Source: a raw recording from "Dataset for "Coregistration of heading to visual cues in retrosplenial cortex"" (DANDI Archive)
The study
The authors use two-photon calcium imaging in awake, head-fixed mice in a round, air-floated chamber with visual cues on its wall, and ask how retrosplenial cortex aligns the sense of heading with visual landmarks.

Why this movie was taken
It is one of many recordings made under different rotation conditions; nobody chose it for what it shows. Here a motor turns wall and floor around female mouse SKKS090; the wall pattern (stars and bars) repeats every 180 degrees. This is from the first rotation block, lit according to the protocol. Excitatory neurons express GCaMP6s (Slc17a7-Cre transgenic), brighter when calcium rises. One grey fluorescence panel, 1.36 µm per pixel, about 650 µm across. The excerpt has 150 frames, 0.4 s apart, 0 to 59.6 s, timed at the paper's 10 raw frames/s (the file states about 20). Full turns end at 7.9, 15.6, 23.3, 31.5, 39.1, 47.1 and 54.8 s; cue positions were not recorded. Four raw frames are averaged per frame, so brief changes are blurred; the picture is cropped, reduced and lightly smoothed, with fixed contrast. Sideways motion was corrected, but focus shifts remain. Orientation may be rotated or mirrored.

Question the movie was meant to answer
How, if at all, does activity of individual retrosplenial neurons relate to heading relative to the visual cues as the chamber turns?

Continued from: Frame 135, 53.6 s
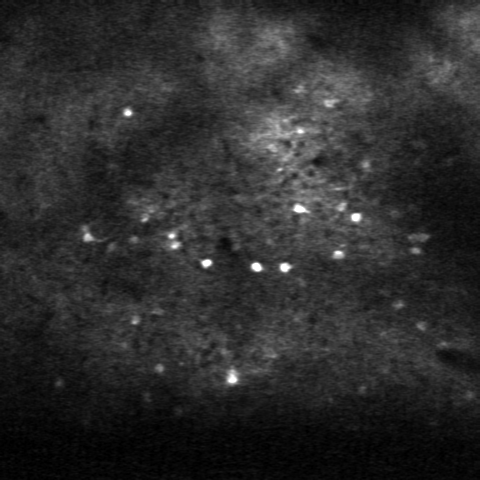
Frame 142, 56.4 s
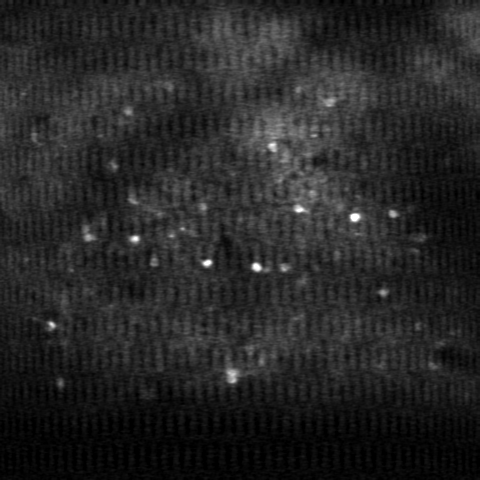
Retrosplenial cortex is coming down from the shared calcium rise while a different tissue layer passes through view. Neuropil brightness holds about two-fifths above rest until 54.4 s and falls to about a fifth by 56 s, as calcium clearance allows. The dark somata depart most from their usual arrangement at 54.4–55.2 s and then move back toward it, though interference has returned and makes faint changes unreliable.

A soma within the upper bright neuropil goes from nearly invisible to very bright by 54.0 s, stays bright to 56.0 s and has begun to fade by 56.4 s. The same soma was lit at 10.4–13.6 s, also during a large shared rise and depth step, but it stayed dark in the similar step near 34 s. It probably did fire, although focus could have revealed it.

By 55.2 s the left-hand pair and two somata near the edge cell largely disappear, and a neuron above the central gap appears, mostly because of the plane. The upper left-hand pair member does not surge in its once-per-turn window at 55–56 s. The edge neuron rises only weakly, from 54.0 to 55.6 s, then declines, so its run of turn-start surges is not clearly continued, and lost focus could hide it. A far lower-left neuron brightens sharply by 56.0 s and persists, with a thin process visible by 56.4 s; it was also seen near 13, 36 and 44 s.

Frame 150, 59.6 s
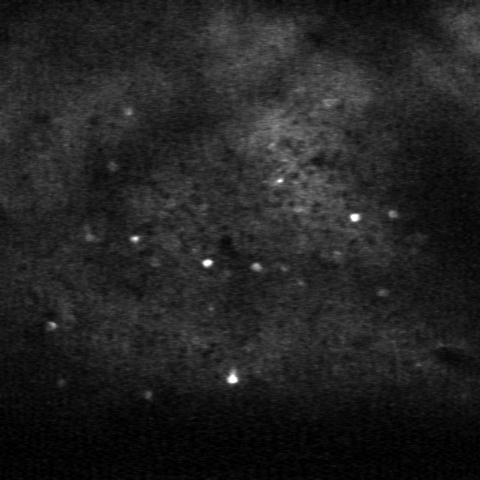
Retrosplenial activity ends staggered as the tissue settles back into its usual plane. Between 56.8 and 57.6 s the edge neuron drops to about half its brightness, a small soma or process in the neuropil appears, and the lowest bright soma saturates. The sharp changes could mix firing with the last of the depth shift; the dark, probably quiet somata also sharpen, though fading interference helps reveal them.

Thereafter their arrangement stays fairly constant and the neuropil is at its resting level, so slower changes are easier to trust. The neuron across the central gap from the left-hand group, the outlying lower neuron and the upper neuropil soma fade over about two seconds, as calcium clearance allows, while the near-side gap neuron and the one beyond the edge cell stay bright.

Across these seven turns, no followed neuron shows a dependable once- or twice-per-turn rhythm. The outlying lower neuron peaked once per turn from 13.6 to 36.4 s, and the edge neuron rose at three successive turn starts, but the first then drifted earlier and the second weakened, and both partly followed focus changes. That does not exclude heading tuning: retrosplenial neurons may encode it, but depth shifts, clipping and unknown cue positions leave the question unresolved here.

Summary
Retrosplenial cortex can combine visual landmark input with head-direction signals relayed through the thalamus; in other work its head-direction code runs nearly in step with the thalamic relay (PMC10932540). Vision is a major heading cue here because the fixed head gives no vestibular rotation signal, though the moving floor may also be felt through the paws. GCaMP6s reports spiking slowly, as somatic calcium.

Activity was sparse and staggered from 0 to 7.6 s. Seven times, near 10.0, 20.0, 28.0, 32.8, 42.0, 49.2 and 53.6 s, the neuropil then brightened across the field by about 20–55% and faded over roughly 1–2 s, as a calcium rise shared by many cells would. Some of these rises came with a change of imaged depth (clearest at 10.4–12.4, 33.2–35.2 and 53.6–55.6 s), but others left the pattern of dark somata almost unchanged, so depth alone does not explain them. Between rises, the set of active neurons changed slowly: two lower neurons bright early were quiet after about 20 s, one near the central gap was silent until about 25 s and then stayed bright, and an isolated neuron, after briefer rises near 19.6 and 32 s, held a long response from about 40 to 54 s.

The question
The movie does not answer this question clearly; it gives at most weak, partial evidence. Neurons brightened at different times, as heading tuning would allow, but none repeated dependably once or twice per turn. Among 60 somata, five repeated from turn to turn more than expected at the 5% level, where three would by chance, and the strongest repeat was weak (average correlation 0.23). A modest tuned response added artificially to the same traces was found in about nine of ten, so strong, stable tuning in most of these cells is unlikely. Two partial candidates remain. The first member of the "handover" pair peaked near 13.6, 21, 29 and 36.4 s, once per turn, then came progressively earlier; a distant left-hand neuron rose with it. The neuron at the lower edge of the bright neuropil rose at three successive turn starts (about 31.5, 39.5 and 47.5 s), but also at 28.4 s, and only weakly near 55 s. The isolated neuron (19.6 s) missed its predicted rises near 22.5–24 and 26.1–27.3 s. Focus changes, saturation, slow indicator decay, only seven turns and unknown cue positions limit the test, so tuning is not excluded.

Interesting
1. Six of the seven shared rises followed, within about 1.2 s, a brief moment when the early saturated cell shrank and dimmed and then recovered, too fast for calcium (for example 19.2–19.6, 26.8–27.2 and 48.0–48.4 s). Chance alignment would give about two. The mouse may have moved, displacing the brain, with arousal then driving widespread firing; movement-linked focus shifts of several microns are known in awake mice (PMC7318612). The rises were scattered across the turn, and a slower-turning recording from the same mouse also showed shared rises at scattered phases, so they do not look locked to the cues. I am moderately confident in the sequence, less in its cause. Filming paws and pupil, with a static red marker to track depth, would test this.

2. The early saturated cell stayed bright through all seven turns apart from brief focus dips. The very bright cell at the neuropil edge did not: it faded to less than half from about 43 to 47 s, stayed mostly dim until 52 s, then recovered by 53 s. The second cell's slow fade looks like a real fall in firing; the first could fire persistently or have high resting calcium or indicator. Cell-attached recording with unsaturated imaging would separate these.

3. The lowest bright soma is an adjoining pair of bodies. The upper dominates near 13.6 and 30–38 s, the lower from about 41.6 s, and both show together between, for example at 16.4, 22.0 and 44.4 s. They may be neighbours firing at different times or lying at slightly different depths. Because both can appear in one plane and the exchange outlasts several focus changes, I lean toward firing, with low confidence. Fast volumetric imaging would follow both together.

